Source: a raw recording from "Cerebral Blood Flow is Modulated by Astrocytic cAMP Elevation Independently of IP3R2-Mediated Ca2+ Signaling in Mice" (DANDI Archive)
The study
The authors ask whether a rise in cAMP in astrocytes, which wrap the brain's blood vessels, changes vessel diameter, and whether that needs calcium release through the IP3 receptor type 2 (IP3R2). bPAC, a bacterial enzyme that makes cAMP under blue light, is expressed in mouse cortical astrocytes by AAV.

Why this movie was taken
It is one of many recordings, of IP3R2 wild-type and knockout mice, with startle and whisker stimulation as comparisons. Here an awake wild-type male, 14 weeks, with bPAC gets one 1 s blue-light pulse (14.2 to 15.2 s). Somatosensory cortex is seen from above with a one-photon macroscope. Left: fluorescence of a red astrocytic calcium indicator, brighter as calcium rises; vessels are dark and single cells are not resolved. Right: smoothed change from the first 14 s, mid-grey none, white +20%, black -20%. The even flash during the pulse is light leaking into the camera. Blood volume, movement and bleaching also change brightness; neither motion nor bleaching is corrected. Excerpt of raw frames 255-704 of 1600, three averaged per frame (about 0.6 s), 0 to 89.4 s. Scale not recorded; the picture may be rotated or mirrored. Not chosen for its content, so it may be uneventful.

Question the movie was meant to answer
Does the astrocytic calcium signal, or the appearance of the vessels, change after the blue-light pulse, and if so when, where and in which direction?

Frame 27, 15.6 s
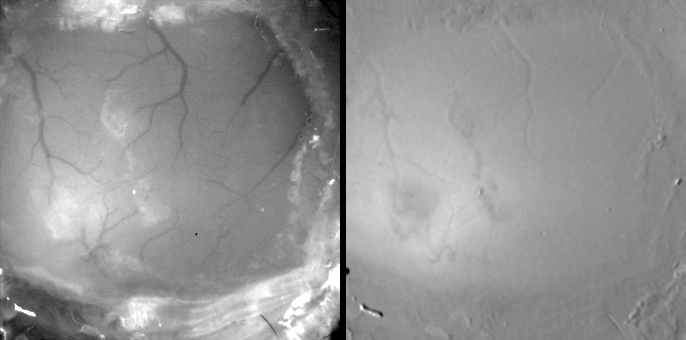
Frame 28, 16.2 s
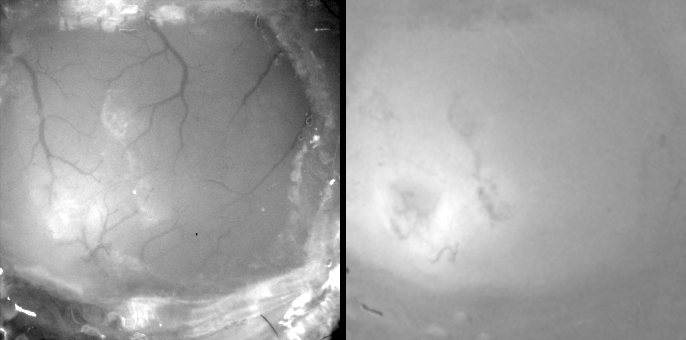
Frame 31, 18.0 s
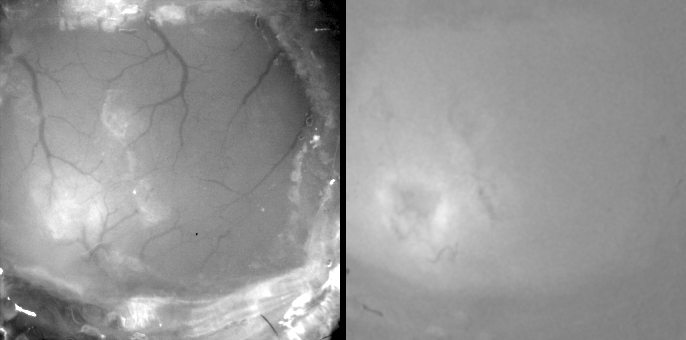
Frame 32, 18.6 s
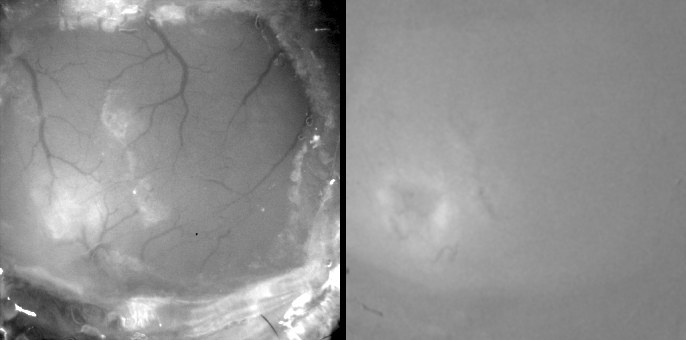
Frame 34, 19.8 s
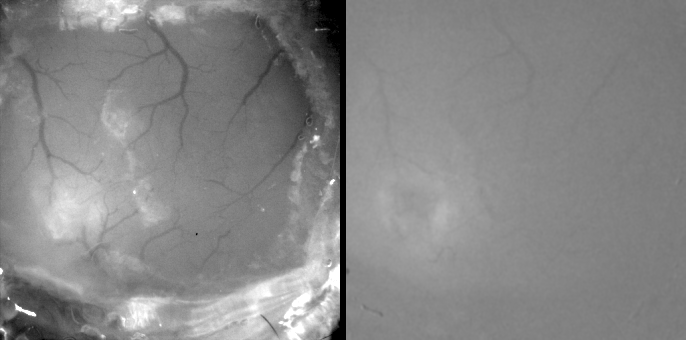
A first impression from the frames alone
After the light, calcium rises in two hot flanks around a weakly responding core, unlike the spontaneous elevation. From 15.6 s the indicator signal builds in the dark and peaks near 16.8 s. The excess is concentrated in two flanks that persist after the wider cortex has faded (18.6 to 20.4 s). The elevation at 0 to 0.6 s shares the broad gradient and the weak core but has no hot flanks. A shared arousal signal read out through uneven indicator expression should give the same map both times. The extra flank component is therefore the best candidate for a local effect of bPAC-made cAMP, perhaps where a viral deposit left high expression around damaged or saturated tissue. The cause is inferred. A stronger arousal event with a non-linear indicator could also recruit the flanks.

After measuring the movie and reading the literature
Light-evoked signal is a disc, not two flanks
After a blue flash, the red calcium-indicator signal in one mouse's cortex gains an extra local boost lasting several seconds; it looks like two bright flanks mainly because the middle of that patch responds weakly to spontaneous events as well, and whether the enzyme bPAC causes the boost is untested.

The decisive controls are missing: no movie lacks bPAC, the startle recording contains no comparable event, and beam position and expression are unknown. What follows is about the pattern; its cause is untested.

When an awake mouse sees a flash, astrocytes over much of the cortex may brighten together. Does light on bPAC-expressing astrocytes add something local, and is it two hot flanks?

In this mouse something local is added, in 2 of 2 blue-light trials. In the main movie the flanks reach at least 21% at 16.8 s, against 16% in the upper cortex; during the spontaneous elevation they were weaker than the upper cortex, 5.3 against 6.6%. In the second trial a spontaneous rise just precedes the pulse. The two spontaneous maps agree (r = 0.985) and the two tail maps agree (r = 0.984). A larger arousal signal through one indicator curve does not explain the difference: at matched upper-cortex size the right flank is twice as bright as it was spontaneously.

The shape needs correcting. The core is equally weak in spontaneous events (core/flank 0.67-0.69) and after light (0.62-0.72). Dividing the light map by the spontaneous map, even one taken from the other trial, makes core and left flank nearly equal (2.21 and 2.19 at 18 s), with 2.68 in the right flank and 1.25 in the upper cortex. The two spontaneous maps divided by each other are nearly flat. So a mostly filled disc, with a modest right-flank excess, is the better reading. It assumes that responses multiply; if they add, a ring remains, and a Gaussian fit does not decide. No ring appears in the 3 other mice.

The cause stays open. A focus in the same part of the picture appears in 5 of 5 blue-light movies, including the one knockout, as a fixed beam or injection site would give. There it does not need IP3R2, or is not purely calcium. The local part halves in 2.4-4.8 s in all five, slower than R-GECO1 photoactivation, but its rise in the dark is marked only in the main movie. Photoswitching, known in related red indicators, may contribute.

A weaker lead is that the lit patch joins later spontaneous events more strongly for some tens of seconds, in 3 of 4 wild-type movies and not clearly in the knockout. The decaying tail could produce this.

Averaging blurs the onset and clipping hides the true peak, but unclipped frames 32-36 show the same pattern. The source paper could not be found. In kind, a focal light response on a global startle response is expected (a check for the startle part); what is left is a caution about reading hot flanks from such maps.

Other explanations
1. Same arousal map, only larger, through one indicator curve: 0.07. Against: matched-amplitude and monotonic tests in both trials. A calcium operating point that varies from place to place is not excluded.
2. Pure blue-light photoactivation of the red indicator: 0.15 as sole cause, higher as a contributor. For: known in mApple-based indicators; focal; in the knockout; little dark rise in 3 of 5 movies (1.1-1.2x). Against: R-GECO1 half-life 0.56-0.94 s, local half-decay 2.4-4.8 s in 5 of 5; a 1.9x rise in the main movie. The indicator is not named in the record.
3. Blood volume or response of naive tissue to light: 0.1. Light alone dilates vessels in naive mice; dilation should darken the red signal (inference). Vessel diameter was not measured.
4. True ring of damaged or high-expression tissue, as the first reader suggested: 0.25 for the shape; fits the additive residual; untestable without histology.
5. Motion or focus: edges at frame 27, but the pattern is smooth, outlasts them and repeats; under 0.03.
6. Display, averaging or excerpting: three-frame averaging (0.6 s) blurs the onset and clipping flattens the peak; neither makes the pattern in clean frames 32-36. The baseline window includes the 0 s elevation, but I re-based each map just before the event.

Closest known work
Nearest opened: PMC3586699 (passages opened): blue light photoactivates R-GECO1, half-life 0.56-0.94 s, mimicking calcium. Same: blue pulse and red indicator. Differs: here a tail of seconds in 5 of 5 movies.
PMC10487464 (passages opened): macroscope and blue LED with astrocytic Opto-alpha1AR; awake controls also dilate (17.9%), attributed to seeing the light and startle. Same: global startle confound. Differs: Gq receptor, vessel diameter.
PMC13167472 (passages opened): jRGECO1a and RCaMP3 photoswitch under blue light.
PMC6981284 (passages opened): noradrenaline drives fast astrocytic calcium and slower cAMP in vivo. Differs: no light-made cAMP in the passages read.
PMC4468581 (passages opened): local blood-flow focus after astrocyte ChR2 stimulation, not in normal mice. Differs: flow, not calcium.
PMC5290324 (abstract only): light alone dilates vessels in naive mice without exciting astrocytes.
Left as new: only the reading, in one mouse, that an apparent ring is mostly a disc seen through a weakly responding core.

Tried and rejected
Startle recording of the same mouse as refuting control: no event above 0.6%, no stored startle times. Locating the beam from the leak: centroids differ between movies and do not generally match the foci. Late dimming: partly matches the response disc (r -0.56 main, -0.84 trial 81), but bleaching and blood volume cannot be separated. Absolute instead of fractional change: the ring remains, so bright static background alone does not explain the weak core (camera offset unknown). Gaussian fit as proof of a disc: dropped. Dark rise as a general argument against photoactivation: dropped, marked in 1 of 5 movies after rebuilding clipped pixels.

